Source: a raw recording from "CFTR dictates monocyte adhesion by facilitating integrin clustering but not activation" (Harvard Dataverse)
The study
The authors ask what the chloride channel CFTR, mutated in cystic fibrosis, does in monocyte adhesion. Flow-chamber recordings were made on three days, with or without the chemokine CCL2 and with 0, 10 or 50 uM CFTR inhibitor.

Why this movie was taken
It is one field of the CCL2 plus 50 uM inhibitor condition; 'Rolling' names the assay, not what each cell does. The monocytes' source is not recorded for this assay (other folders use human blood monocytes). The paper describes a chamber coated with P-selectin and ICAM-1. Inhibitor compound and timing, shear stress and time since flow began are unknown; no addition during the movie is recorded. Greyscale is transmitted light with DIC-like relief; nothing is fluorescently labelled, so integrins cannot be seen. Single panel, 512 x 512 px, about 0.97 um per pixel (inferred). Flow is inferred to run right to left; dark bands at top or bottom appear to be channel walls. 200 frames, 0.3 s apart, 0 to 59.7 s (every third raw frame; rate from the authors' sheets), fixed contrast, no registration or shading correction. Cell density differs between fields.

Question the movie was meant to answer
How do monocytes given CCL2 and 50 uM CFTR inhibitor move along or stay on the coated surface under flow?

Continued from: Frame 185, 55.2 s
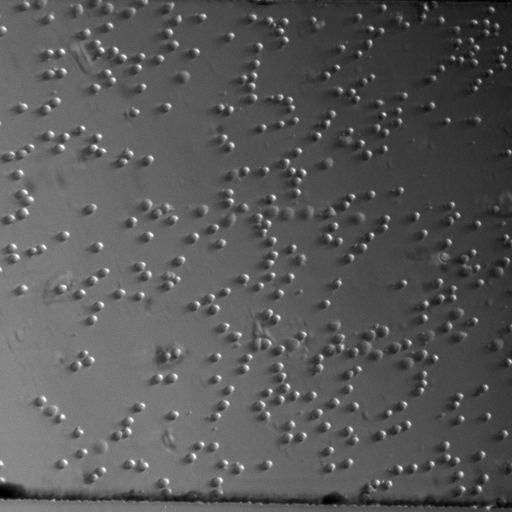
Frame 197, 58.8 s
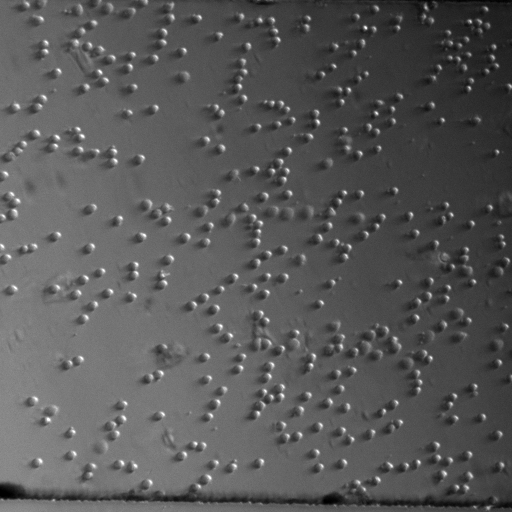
Rolling persists to the end of the minute, most monocytes gaining about 5 to 16 µm in 3.6 s, and one shows how being held up can precede release. A compact cell overlapping a fixed soft-edged cell, just above midfield, advances only about 2 µm by 57.0 s, then is gone by 57.6 s with no match downstream; its follower rolls on about 10 µm. Resting partly on the soft cell, it probably had few P-selectin bonds left to resist flow. Contact with stuck cells can thus delay a monocyte without securing it. Groups elsewhere creep on through the same moment, so a local failure of adhesion is more likely than a general surge in flow.

The arrest-like cell has held since the first frame, about 59 s, and two rollers have closed up behind the fixed downstream-edge cell. Across the movie, selectin-like braking continues and lasting holds stay rare and isolated. Weak chemokine-triggered integrin adhesion, whether from poor activation or poor clustering, would fit, but blaming CFTR inhibition needs the uninhibited CCL2 fields.

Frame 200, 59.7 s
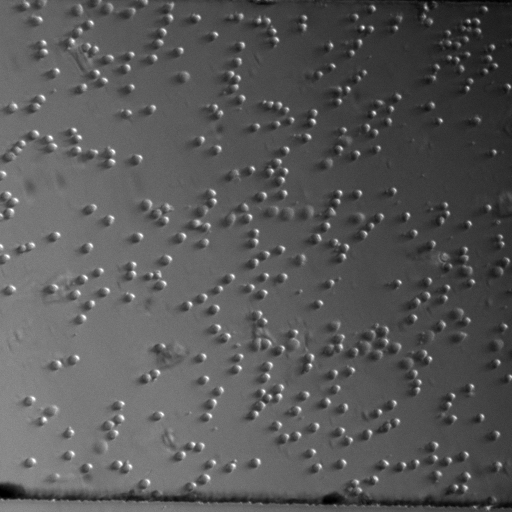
Most monocytes are still rolling as the movie ends, gaining about 1 to 4 µm in 0.9 s, and one shows release and renewed braking in two steps. In a midfield column, a compact cell slips about 14 µm by 59.1 s, lingers beside a fixed soft-edged cell, then apparently skips roughly 40 µm by 59.7 s and ends against a slower roller. Its column-mates gain only 2 to 5 µm. It probably lost its P-selectin tethers, was held briefly by the soft cell, then broke free; new bonds or the roller may stop it next.

Near the lower wall, one of a touching pair vanishes after 59.4 s, and a faint, blurred body appears about 30 µm downstream. This is probably the detached cell caught in flight, like the brief faint bodies noted earlier.

The arrest-like cell holds to the end, the full minute, still a rare exception.

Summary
Monocytes in this chamber roll on bonds that must be renewed continually, presumably PSGL-1 on P-selectin; CCL2 would normally add integrin-mediated arrest. From 0 to 59.7 s most compact cells crept downstream at roughly 1 to 5 µm/s, median about 2.3 µm/s, with no general slowing. Braking varied between cells and moments: some slipped 10 to 40 µm and then slowed (4.2–5.4, 23.7–24.3 and 46.8–47.7 s), which fits lost and renewed tethers. Others vanished from groups (by 17.4, 39.0 and 57.6 s), probably swept away; several brief faint bodies (21.9, 30.3–30.6 and 59.7 s) are best read as cells caught slipping or leaving, not rupturing. Clusters formed when followers caught slower or fixed cells, and later opened.

About 16% of tracked cells were fixed at any time, soft-edged cells included, with no rise over the minute. The arrest-like cell kept its spot from the first frame to the last. Several other compact cells did too, including the leader of the four-cell group, which a follower slid past near 54 s. Soft-edged cells stayed fixed, and several that seemed to appear were only uncovered by passing rollers.

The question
Given CCL2 and 50 µM inhibitor, most monocytes rolled slowly, a minority stayed fixed, and some slipped or detached. Nearly every position held at the end was already held in the first seconds, and no convincing new long-lived arrest was seen, although crowded spots hide some cells. The movie therefore answers how the cells move, but only partly whether they stay.

It cannot show that CFTR inhibition weakened arrest. Measured the same way, a second field of this condition had 19% fixed, two fields without CCL2 or inhibitor 11 and 20%, and two with inhibitor alone 9 and 79%; rollers moved at about 1.8 to 2.7 µm/s in all six. Variation between fields exceeds any treatment difference visible here. The CCL2-only fields are needed, matched for shear, density and time under flow. Integrins are not visible; work on CFTR-deficient monocytes reports failed integrin clustering with activation intact (PMC13685610), which this movie cannot test.

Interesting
1. Several compact cells stay fixed for the minute without obvious spreading while neighbours roll. They could be a subset with active, clustered LFA-1, strongly selectin-bound or nonspecifically stuck. The immobility is certain, the cause unknown, and since they were fixed before filming, CCL2 need not be responsible. LFA-1 or P-selectin blockade, an ICAM-1-free coating and activation and clustering reporters would help separate these.

2. Many fixed soft-edged cells lie in a streamwise row in midfield and in a patch below it. Similar flow-aligned bands, much denser, appear in one inhibitor field without CCL2, so the pattern does not require the chemokine. It could reflect a coating defect, damage, or cells captured behind earlier ones. The pattern is clear; the explanations are guesses. A viability dye, refocusing, imaging of the coating and recording from the start of flow would test them.

3. Contact seems both to delay monocytes and to precede sudden slips or loss, as at 4.8–6.3, 53.1–53.4 and 57.0–57.6 s, where a roller rode onto a fixed cell and then left. Crowded cells may share fewer surface bonds, or local flow may dislodge them. Confidence is moderate for the association and low for cause. Tracking release against neighbour distance, diluting cells and blocking PSGL-1 or L-selectin would test this.

